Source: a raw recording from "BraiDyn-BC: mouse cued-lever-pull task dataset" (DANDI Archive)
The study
Water-restricted, head-fixed mice learned over 15 sessions to pull a lever with the right forelimb within 1 s of a tone and hold it for a water drop, while the dorsal cortex was imaged through the intact skull. The collection relates cortex-wide activity to movement and learning.

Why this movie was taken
It is one excerpt of many, not chosen for its content, from training day 4 of an awake female VGluT1-Cre::Ai162 mouse (VG1-GC#119, 159 days). GCaMP6s in excitatory neurons reports population calcium, not single cells. Left: blue-excited fluorescence, fixed contrast, gamma 0.8. Right: blue minus violet dF/F against each pixel's 25th percentile in the clip, -7.2% (black) to +19.5% (white); some blood-flow signal may remain on vessels. Olfactory bulbs top, visual cortex bottom, left hemisphere left. 199 frames, 0-59.4 s, about 0.3 s each (9 raw frames averaged, so faster events blur); motion-corrected by the authors; spatial scale not recorded. Tones (0.2 s) with successful pull: 3.9, 30.9, 41.9, 48.3, 57.0 s; missed: 22.5 s. Water: 4.3, 31.3, 42.4, 48.5, 57.4 s. Pulls and licks also occur outside trials; body movement varies throughout.

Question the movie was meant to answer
Does cortical activity change around tones, pulls, licking, water or body movement, and if so where, when and how alike in both hemispheres?

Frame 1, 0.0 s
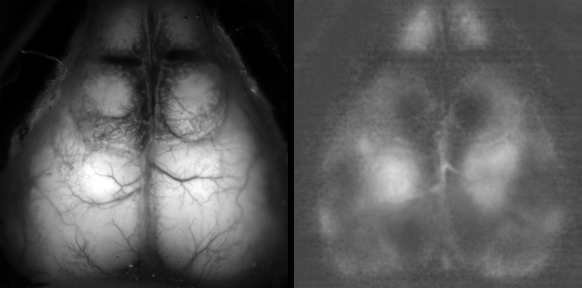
The excitatory (VGluT1) neurons of the dorsal cortex are being filmed through the intact skull. When they fire, calcium enters and GCaMP6s brightens, so each pixel sums the cell bodies, dendrites and axons of many neurons, smoothed over hundreds of milliseconds by the slow indicator. From front to back lie the olfactory bulbs, frontal motor areas, limb and trunk somatosensory cortex, and visual cortex. In other mouse work, motor and somatosensory areas are reciprocally connected, callosal axons link the hemispheres, and movement and arousal drive much of the cortex. Here a tone calls for a right-forelimb pull, whose control and touch feedback should favour the left hemisphere, whereas licking and body movement should engage both.

Before the first tone (3.9 s), the cortex is already active, and the mouse is pulling the lever without a cue (logged at 0.0-0.3 s). Calcium is raised in both hemispheres in a central patch, probably limb and trunk somatosensory cortex with adjoining motor cortex; it is compact and stronger on the left, but stretched forward and outward on the right. That pull and the posture around it could drive the patches, though their onset is not in view. Both bulbs are also raised, perhaps with sniffing, while medial frontal and much of posterior cortex stay low. The bright midline sinus and its branches are probably residual blood signal, not neuronal firing.

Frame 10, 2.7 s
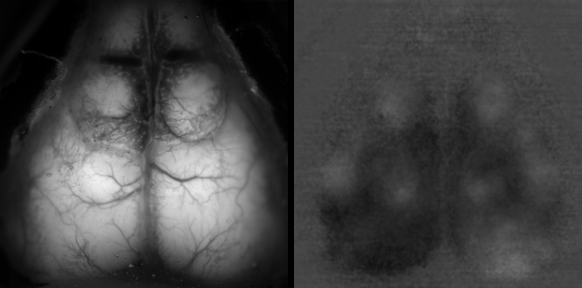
The cortex leaves its opening active state before any tone, so this is spontaneous, probably the end of a movement or arousal bout. Calcium in both central patches declines gradually until 1.8 s, then drops quickly. Both bulbs stay high until about 1.2 s and are near baseline by 2.4 s, perhaps as sniffing subsides. GCaMP6s clears slowly, so firing probably fell before the signal did.

The last central activity shrinks to a small focus at the back inner edge of each patch, probably hindlimb or trunk cortex. This mirrored pair suggests shared drive, through callosal axons or common thalamic input. Posterior cortex is less matched: by 2.7 s the left has fallen below its 25th-percentile baseline while a right visual patch stays raised. Faint spots in both frontal motor areas emerge at 2.7 s, too weak and brief to call preparation.

The midline vessels lost their bright signal by 0.6 s, supporting a non-neuronal origin.

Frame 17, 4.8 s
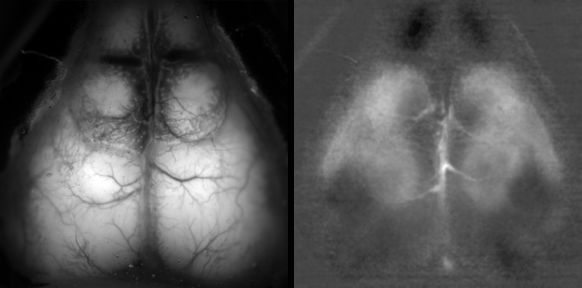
The cortex passes from stillness into a rewarded pull, recruiting areas in sequence. Before the tone (3.9 s), calcium in limb and lateral somatosensory cortex sinks below baseline on both sides and the bulbs follow, while the load sensor records little body movement. A medial frontal rise begins at 3.6 s, ahead of the tone. At 3.9 s, as the tone starts but before the first logged pull and lick (4.2 s), a medial band with probably retrosplenial cortex jumps to about 6-7% above baseline in both hemispheres, and it is already falling by 4.2 s. It therefore cannot be feedback from the pull; it fits the tone, arousal or movement initiation.

From 4.5 s, around and after water (4.3 s), activity shifts outward: anterolateral motor cortex, a lateral strip that is probably orofacial, and limb cortex rise. Licking and pulling are both logged now, and the near-mirror pattern suits licking and body movement; the slightly stronger left frontal side could reflect the right-forelimb pull, but one trial cannot separate them. The bulbs stay low.

The midline vessels and skull edges brighten as licking starts. Blood leaving the veins or slight up-down motion could do this; in other mice, haemoglobin in the large midline veins falls quickly at movement onset [PMC11931294].

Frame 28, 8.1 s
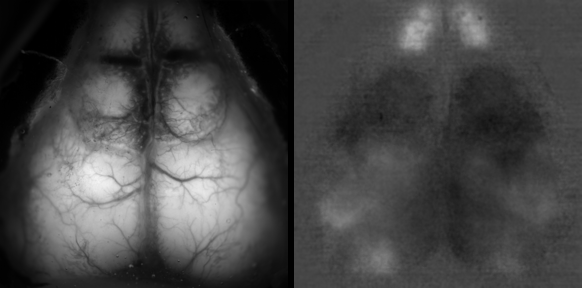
The cortex runs through the rest of the post-reward bout and then shuts down from front to back. Until licking stops (last contact 6.5 s), anterolateral motor cortex and the lateral, probably orofacial, strip stay active on both sides, as expected if they drive the tongue and jaw and receive their feedback. Limb somatosensory cortex then becomes dominant, strongest on the right at 6.6 s but on the left by 6.9 s; at 7.2 s the left forelimb region is about 12% above baseline against 5% on the right, and it still outlasts the right at 7.5 s. The rewarded pull ended at 6.0 s and the lever moved once more at 6.5 s, so feedback from that last touch or release by the right forelimb is plausible, with posture as an alternative.

By 8.1 s, frontal and lateral cortex have fallen below baseline as body movement wanes, leaving weak posterolateral and visual foci, stronger on the left. The bulbs move oppositely: they are back above baseline by 6.0 s, while licking is still going on, and climb to 8.1 s, perhaps with sniffing. At the start, bulbs and cortex were high together, so the two are not simply antagonistic.

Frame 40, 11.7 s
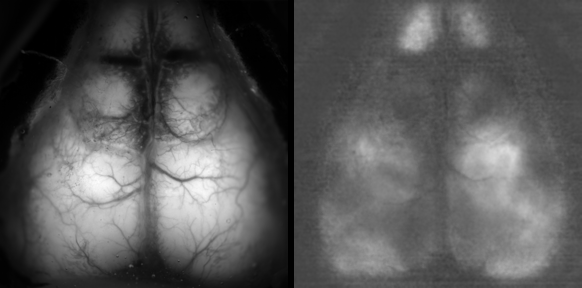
The cortex repeats, with no tone or trial water, much of the sequence seen around the first trial, this time around a self-initiated lever pull with licking (both logged from 9.8 s). Calcium sinks first in frontal and lateral cortex (8.7 s), with the bulbs falling too, during a pause with little body movement. From 9.3 to 9.6 s limb and lateral somatosensory cortex are deeply low on both sides while a medial strip, from frontal motor to probably retrosplenial cortex, climbs to about 5% above baseline, again before the lever moves. As no cue sounded, this rise fits initiating an action after rest better than hearing a tone. In other mice, cortex-wide activity predicts self-initiated lever pulls seconds ahead [PMC9671502].

Once the pull and licks begin, frontal motor cortex is up by 9.9 s, then anterolateral and limb cortex by 10.5 s, and the midline vessels and skull edges brighten as they did when licking began in the first trial.

Activity then moves backward: frontal cortex fades while posterolateral and visual areas rise and the bulbs recover. Limb cortex ends stronger on the right, hinting at left-limb or postural feedback rather than right-forelimb use alone.

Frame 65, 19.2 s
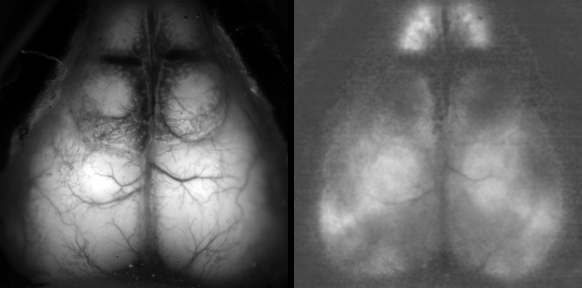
The cortex stays engaged without any tone or trial water for most of this stretch, with the limb and trunk somatosensory patches active in both hemispheres. Repeated uncued lever pulls are logged, and body movement is the strongest of the clip around 12-14 s and again at 18-20 s, so limb and postural drive explain the patches well. By 12.9 s the left patch has caught up with the right, so the right-sided bias at 11.7 s was transient. At 14.1 s both contract to compact cores while frontal motor cortex falls below baseline, and by 14.7 s the cores themselves have almost faded, so the long bout has a brief break.

It restarts at 15.0 s with a lever pull and a short lick bout (15.0-15.4 s): anterolateral motor cortex and the lateral, probably orofacial, strip rise on both sides, as after water. The bulbs were already falling from 13.8 s, before those licks, so licking did not cause their dip. By 16.8 s this pattern has gone.

Limb activity then rebuilds, joined by an oblique band reaching bilateral posterolateral foci, perhaps barrel-border or auditory association cortex. By 19.2 s medial frontal cortex joins too, without the lateral sinking that preceded earlier medial rises.

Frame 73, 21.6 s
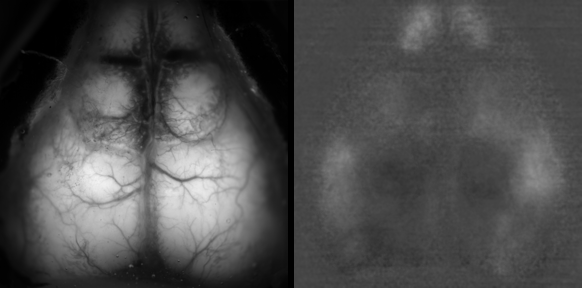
The cortex ends its long untimed bout, then hands activity from limb to lateral sensory areas before the next tone (22.5 s). Limb and trunk somatosensory calcium is still high at 19.5 s, with a small focus brightening on the right, but falls from about 12% above baseline to 2-3% by 20.4 s on both sides. The load sensor drops from one of the session's stronger movement levels to near stillness at this point, so firing probably fell as movement stopped. The right patch fades last, and by 21.6 s both lie below baseline, though incompletely corrected blood flow could deepen the dip.

The bulbs fall even faster, dipping in part below baseline at 20.4 s, then recover by 21.3 s. As they return, a lateral patch rises in both hemispheres, stronger on the right, with weak frontal motor activity. This patch lies behind the strip that rose with licking, in tissue that stayed dark during drinking, and no licks are logged here. It is more likely barrel or neighbouring lateral somatosensory cortex, perhaps active with whisking, and should not be counted as the orofacial pattern.

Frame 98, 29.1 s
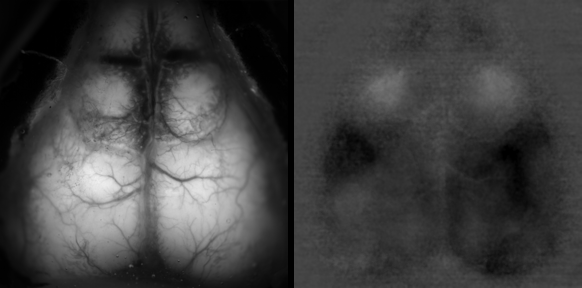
The missed tone (22.5 s) leaves the cortex almost unchanged; the broad response comes only later, with an uncued pull. At 22.8 s the lateral, probably barrel, patches are stronger, especially on the right, while limb and retrosplenial cortex stay at or below baseline. The bulbs have dropped below baseline, weakening the idea that whisking and sniffing drive patches and bulbs together.

At 23.7 s retrosplenial cortex rises to about 6%, as strongly as in the first trial, and the mouse pulls and licks (both logged from 23.8 s), past the 1 s response window. The medial rise therefore goes with this late action, not with the tone. By 24.0 s calcium is raised across both hemispheres; bright midline vessels mean blood flow or motion linked to licking may inflate it. By 25.2 s the bulbs recover and limb, lateral and visual cortex dominate.

Activity drops at 26.1 s, then a further pull (26.9-27.4 s) accompanies a second rise in limb and posterolateral-visual cortex, visual signal peaking at 27.3 s and greatest on the left, while lateral cortex sinks.

By 29.1 s all this has collapsed, with lateral somatosensory cortex deeply low, while paired frontal motor foci emerge in a still mouse.

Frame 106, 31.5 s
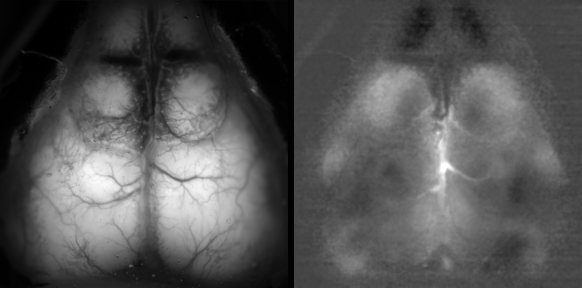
The cortex builds up frontal activity before the tone (30.9 s), then recruits medial and lateral areas around the pull and water. The paired frontal foci spread by 30.0 s into broad frontal motor and probably retrosplenial cortex, fade slightly, then give way at 30.6 s to intense, mirrored activity in anterolateral motor cortex (about 10-11%), as limb, lateral and visual areas sink deeply. No lick or pull is logged between 27.4 and 31.3 s, so this frontal burst is not ordinary lick execution. Anterolateral motor cortex carries preparatory activity for directed licking in other mice [PMC10620095], so anticipation is plausible, though an attempted lick that missed the sensor cannot be excluded.

After the tone, the medial-retrosplenial band rises strongly again at 31.2 s, just as the pull begins (31.3 s). It also rose with the uncued pulls at 9.8 and 23.8 s and not when the tone was missed, so it follows starting an action more than hearing the cue. Just after water (31.3 s), both lateral, probably orofacial, strips rise and limb cortex recovers above baseline as licking starts. The bulbs stay low. No clear left bias marks the right-forelimb pull, and the sharp midline vessel signal at 31.5 s comes with the first licks.

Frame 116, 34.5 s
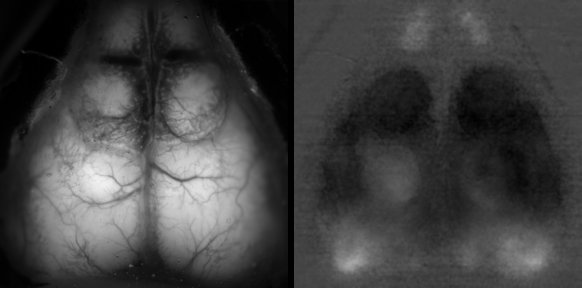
The cortex replays the first trial's post-reward sequence: an orofacial and limb bout, then shutdown from front to back. By 32.1 s the medial-retrosplenial rise has faded, while anterolateral motor cortex, the lateral strips and limb cortex are active on both sides as the mouse licks (contacts logged until 33.2 s) and its body moves. The bulbs recover by 33.0 s while licking continues, so their return does not wait for drinking to end.

Limb cortex then dominates, and by 33.6 s its front outer part, probably forelimb somatosensory cortex, is strongest on the left (about 17% against 12%). In the first trial too, a left bias came within about a second of the last lick. The lever was released at 32.0 s and no later pull is logged, so this bias is rather late for pull feedback alone; the right forelimb may instead be repositioning as the lick bout ends, though two trials prove little.

Frontal and lateral cortex plunge below baseline between 33.9 and 34.5 s as body movement falls to a low level, so firing probably drops with it. A weak left limb core and mirrored posterolateral-visual foci remain.

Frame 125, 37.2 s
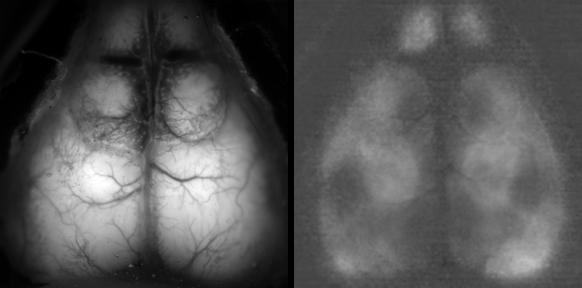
The cortex finishes its post-reward shutdown, then switches abruptly into another untimed active state, this one an uncued pull (36.4-37.9 s) with a short lick bout (36.3-36.8 s). By 34.8 s the left limb core and posterolateral foci are fading and the bulbs have lost their signal. Limb and lateral somatosensory cortex reach a deep, bilateral low at 35.4 s in a nearly still mouse, but anterolateral frontal cortex is already recovering, so the low is not uniform across cortex.

At 36.3 s the midline vessels flash as the first licks land. By 36.6 s anterolateral frontal and limb cortex are active on both sides, as in the licking phase of rewarded trials, a rise fast enough to suggest synchronous excitatory firing. Before it, the medial-retrosplenial band only returns to slightly above baseline, so a strong medial rise does not precede every pull.

By 37.2 s the licks are over but the lever is still held, and the bulbs are high alongside limb cortex, lateral strips and posterolateral-visual cortex, the last strongest on the right. This fits sustained limb and body movement, perhaps with sniffing. A lateral pocket, perhaps barrel cortex, stays low.

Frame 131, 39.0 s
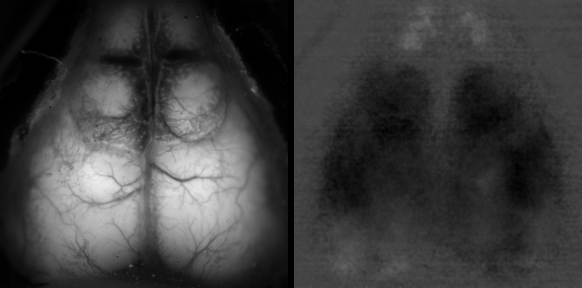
The cortex shifts this untimed bout backward and then shuts down almost everywhere within about 0.6 s, probably as movement and arousal drop together. From 37.5 to 38.1 s frontal activity fades while limb cortex stays active and posterolateral-visual cortex strengthens; the right leads, but the left largely catches up, so the right bias at 37.2 s was partly a timing difference. The bulbs climb to a strong peak, highest on the left, supporting vigorous sniffing over licking.

The lateral pockets, probably barrel cortex, stay relatively low on both sides throughout, so strong whisker-touch drive is unlikely even if the mouse is sniffing.

Between 38.4 and 38.7 s bulbs and cortex fall together, and by 39.0 s frontal and lateral areas are deeply below baseline. GCaMP6s normally clears more slowly, so blood flow left after correction may steepen this fall. Weak bulb signal, left posterior foci and a faint right limb spot outlast it.

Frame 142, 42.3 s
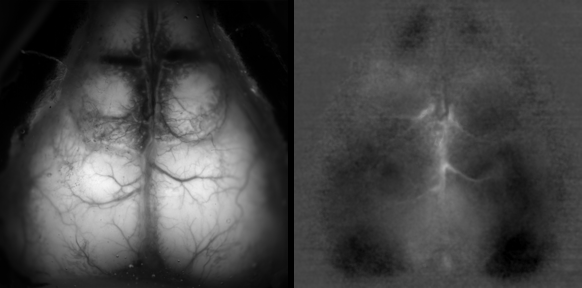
The cortex goes from a deep bilateral quiet state into its third rewarded trial, again with a medial rise just before the pull. Limb and lateral somatosensory calcium bottoms at 39.6 s while the bulbs drop below baseline, as the load sensor falls to near stillness. The right hemisphere recovers first: a right visual focus brightens briefly at 39.9 s, and right lateral cortex is up before the left. By 40.8 s paired frontal motor foci and faint lateral patches are up around still-low limb cores. Posterior visual cortex also sinks, left first and then both sides, so the quiet state spreads unevenly; incompletely corrected blood flow could deepen it.

The frontal foci weaken by 41.7 s, before the tone (41.9 s), which argues against a steadily building preparation. Probably retrosplenial cortex starts to stand out from the rest at 42.0 s, ahead of the pull and first lick (both 42.4 s), and by 42.3 s it is above baseline on both sides while limb cortex partly recovers. This again places the medial rise at action onset. The midline vessels flash too, so blood or motion may inflate it, though it extends into tissue beyond them. Frontal signal is slightly stronger on the left, compatible with a right-forelimb pull but weak evidence.

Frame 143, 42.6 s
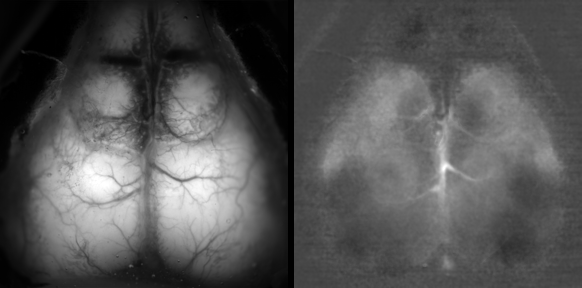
Just after water (42.4 s), the cortex moves from the medial pattern into the orofacial one, for the third rewarded trial in a row. Within one frame, calcium rises in anterolateral motor cortex and along both lateral, probably orofacial, strips, and the retrosplenial area no longer stands out from the rest, although its own signal is still slightly up. Lick contacts begin at 42.4 s, with the drop, so excitatory neurons there are probably driving licking and receiving tongue and jaw feedback. The bulbs are still near baseline after the still period before the trial; they were low before any lick, so drinking did not bring them down.

The recruitment is uneven. Limb cortex has jumped from below baseline to about 5% above it, and a medial frontal pocket rises less than the cortex around it on each side, least on the right. Lateral cortex behind the strips, perhaps barrel cortex, stays near baseline, while the posterior visual lows recover. The strips are closely mirrored, as expected for bilateral mouth movements, and the slight left frontal bias at 42.3 s is less distinct. The midline vessels remain bright as licking continues, so blood or slight motion still contributes there.

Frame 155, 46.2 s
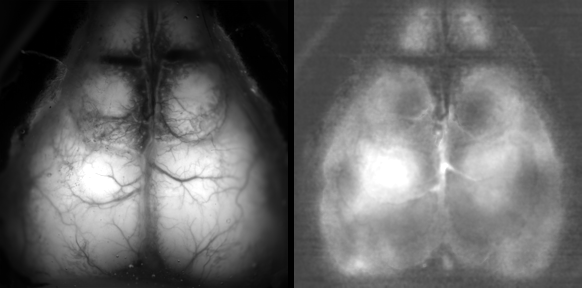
The cortex extends its post-reward bout instead of shutting down, then shifts abruptly into a strongly left-sided limb state. Licking explains the extension: contacts continue through the whole interval, with body movement steadily raised. By 43.2 s limb somatosensory cortex has joined the orofacial strips in both hemispheres, and by 43.8 s it holds bright paired foci. The bulbs recover by 43.8 s with licking in full course, so bulb activity and drinking are compatible. Limb activity then eases, while posterior visual cortex climbs slowly out of its low.

By 46.2 s the left limb patch surges to at least 18% above baseline, reaching the top of the display range, while the right stays near 12%, and a left posterior focus brightens. No lever pull is logged between 42.9 and 48.4 s, so this is not a pull. Right-limb or postural movement off the lever could explain it; the patch is too broad to separate forelimb from hindlimb. The midline vessels, quieter at 45.6 s, flash again, but blood or motion there would not readily produce a one-sided patch.

No clear left bias appears at 45.0 s, so a bias about 2.5 s after water is not a fixed part of the reward sequence.

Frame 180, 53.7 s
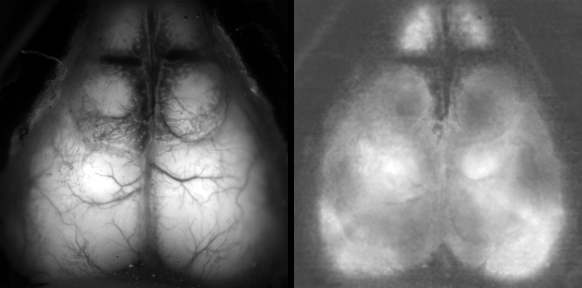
The cortex meets its fourth rewarded trial already in a limb-active, licking state, then moves activity to the back instead of shutting down. The left limb patch shrinks by 47.4 s, then grows again and extends forward from 48.3 s, as the tone sounds (48.3 s), the lever is pulled (48.4 s) and water comes (48.5 s); by 48.9 s its forelimb part is near 18% against 14% on the right. This left bias fits right-forelimb drive and feedback, but the left patch has led since 46.2 s with no pull, so the pull only adds to it. Anterolateral cortex peaks, the bulbs dim slightly and visual cortex dips. No retrosplenial rise stands out. Unlike earlier pulls, this one does not follow a still, lick-free pause, so the medial rise may mark starting an action from rest.

By 49.8 s the limb patches are more balanced and the bulbs recover. Frontal and lateral activity fades by 51.3 s although licking continues, leaving compact limb cores; the right core becomes the brighter by 52.5 s, perhaps as limb use or posture changes.

By 53.7 s bilateral posterolateral-visual cortex surges, strongest on the right, with high bulbs, just after a brief uncued pull (53.1-53.3 s), resembling the uncued-pull bout near 38 s. The midline vessels have dimmed, so motion there is unlikely to explain it.

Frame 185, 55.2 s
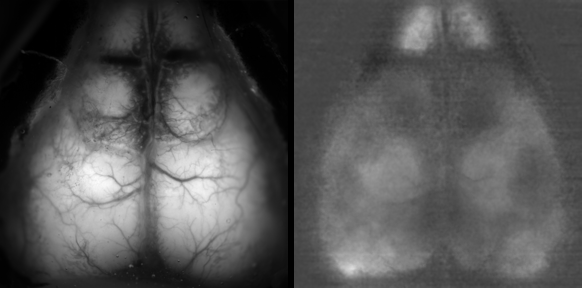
The cortex ends this bout by winding down without switching to another pattern, as the long lick bout stops (last contact 54.2 s) and body movement subsides before the next tone (57.0 s). At 54.0 s the left limb patch peaks while the compact right core dims, reversing the right bias of 52.5 s; changing limb use or posture could do this. The midline vessels flash in that frame with the last licks, so blood or slight motion may add to the peak.

Calcium then declines over about 1.2 s in both hemispheres, leaving weak limb cores while medial frontal and probably retrosplenial cortex return to near baseline. This gradual fall is compatible with firing dropping and GCaMP6s clearing slowly, unlike the steeper collapse near 38.7 s. Posterior visual cortex also fades, the right more than the left, leaving a left focus at the back edge.

The bulbs stay high, only slightly dimmer by 55.2 s, so sniffing, if that is their drive, can outlast the cortical bout; near 38.7 s both fell together.

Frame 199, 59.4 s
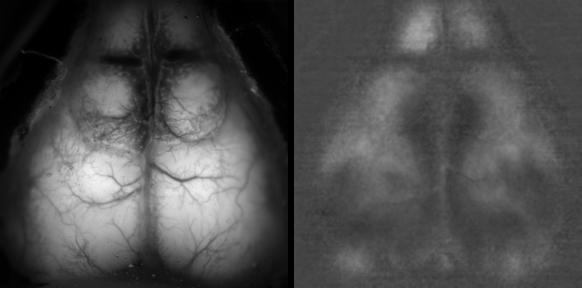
The cortex finishes winding down, then enters its fifth rewarded trial by a different route but reaches the same orofacial pattern after water. By 55.8 s limb activity is almost gone and body movement is low. A right lateral patch, perhaps barrel cortex, appears by 56.1 s and paired frontal foci by 56.7 s, before the tone (57.0 s); the left lateral patch joins around the tone. No lick or pull is logged until 57.4 s, so whisking is a fair guess, and the early right-sided start argues against a pure tone response. Retrosplenial cortex rises only weakly and along with everything else, although this pull follows a pause, so a strong medial rise is not required for a rewarded pull.

By 57.9 s, after water (57.4 s), anterolateral motor cortex, the orofacial strips and limb cortex rise on both sides with logged licking and a held lever, while the lateral patches fade. Bilateral visual foci also brighten to about 7-9%. The midline vessels flash with the licks. The left bulb stays raised while the right is near baseline, so low bulbs are not a fixed part of reward.

By 59.4 s the bout is fading and medial frontal pockets lie slightly below baseline, with no clear left bias marking the right-forelimb pull.

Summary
Excitatory neurons of the dorsal cortex move between a few recurring, largely mirrored activity patterns, reported here by population calcium, and these follow what the mouse is doing. Limb-trunk somatosensory activity marks the opening (0.0 s) and the untimed bouts at 10-20 and 36-38 s, which contain logged uncued pulls and strong body movement. These bouts often shift toward posterolateral-visual cortex (11.7 s) before cortex quiets. Bilateral lows coincide with stillness and precede the first three rewarded tones (3.6, 30.6 and 39.6 s), but the fourth trial begins in limb-active, licking cortex.

When licking starts, with water (4.8, 31.5, 42.6, 57.9 s) or without it (9.9, 15.3, 36.6 s), anterolateral motor cortex and the orofacial strips rise, with or followed by limb cortex. Shutdown then runs from front to back at 8.1 and 34.5 s, but after the third water licking continues for 12 s and the bout runs on through the fourth trial. A separate lateral patch, perhaps barrel cortex, rises without licking (21.6-23.4 s). The bulbs follow body movement rather than licking, perhaps through sniffing. Shared thalamic, callosal or arousal drive could keep the hemispheres matched.

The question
Largely yes for movement, much less for the tone. The missed tone alone changes little (22.8 s); the broad response comes with an uncued pull and licks at 23.8 s. Anterolateral motor activity tracks logged licking (correlation about 0.7).

A medial-retrosplenial rise comes just before or at the start of the pull in the first three rewarded trials (3.9, 31.2, 42.3 s) and also at uncued pulls (9.6, 23.7 s), so it fits starting an action from rest. It is weak at 36.3 and 57.3 s and absent at 48.3 s, when the mouse was already licking; other recordings of this mouse show it before some pulls but not all. A tone contribution in rewarded trials is not excluded.

Matching areas of the two hemispheres are alike (correlations about 0.9 or more). Left limb bias appears at 46.2 s with no pull and at 48.9 s with one, and is no larger during pulls than outside them, so right-forelimb drive is not isolated. Tone, pull, water and licking overlap within about a second, and the midline vessel flashes come mostly with licking, so residual blood or motion signal is itself tied to behaviour and causes cannot be fully separated.

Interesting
1. The bulbs dissociate from cortex. They are still near baseline as licking starts at 42.6 s, recover while it continues (43.8 s), peak with a pull near 38 s, and outlast the bout at 55.2 s. Their low points follow still periods, and over the clip they show almost no relation to licking but follow body movement (correlation about 0.7). In other mice, bulb neurons lock to the sniff rhythm even without odours [PMC7378796]. I am confident of the dissociation but unsure of the cause; a nasal thermistor and video would test it.

2. Anterolateral motor cortex flares on both sides at 30.6 s, just before a tone, with no lick or pull logged for over 3 s, while limb and visual cortex lie deeply low. It could be anticipation of reward or an aborted lick. Confidence in the event is high but in its meaning low; tongue video and many pre-tone periods would test it.

3. Medial frontal pockets lag active anterolateral cortex: they rise only weakly at 42.6 s and lie slightly below baseline at 59.4 s. Local inhibition or competition between motor modules could explain this, as could residual blood signal or baseline choice. Confidence in a neuronal cause is low; imaging interneurons, silencing anterolateral cortex and comparing calcium-independent fluorescence would test it.

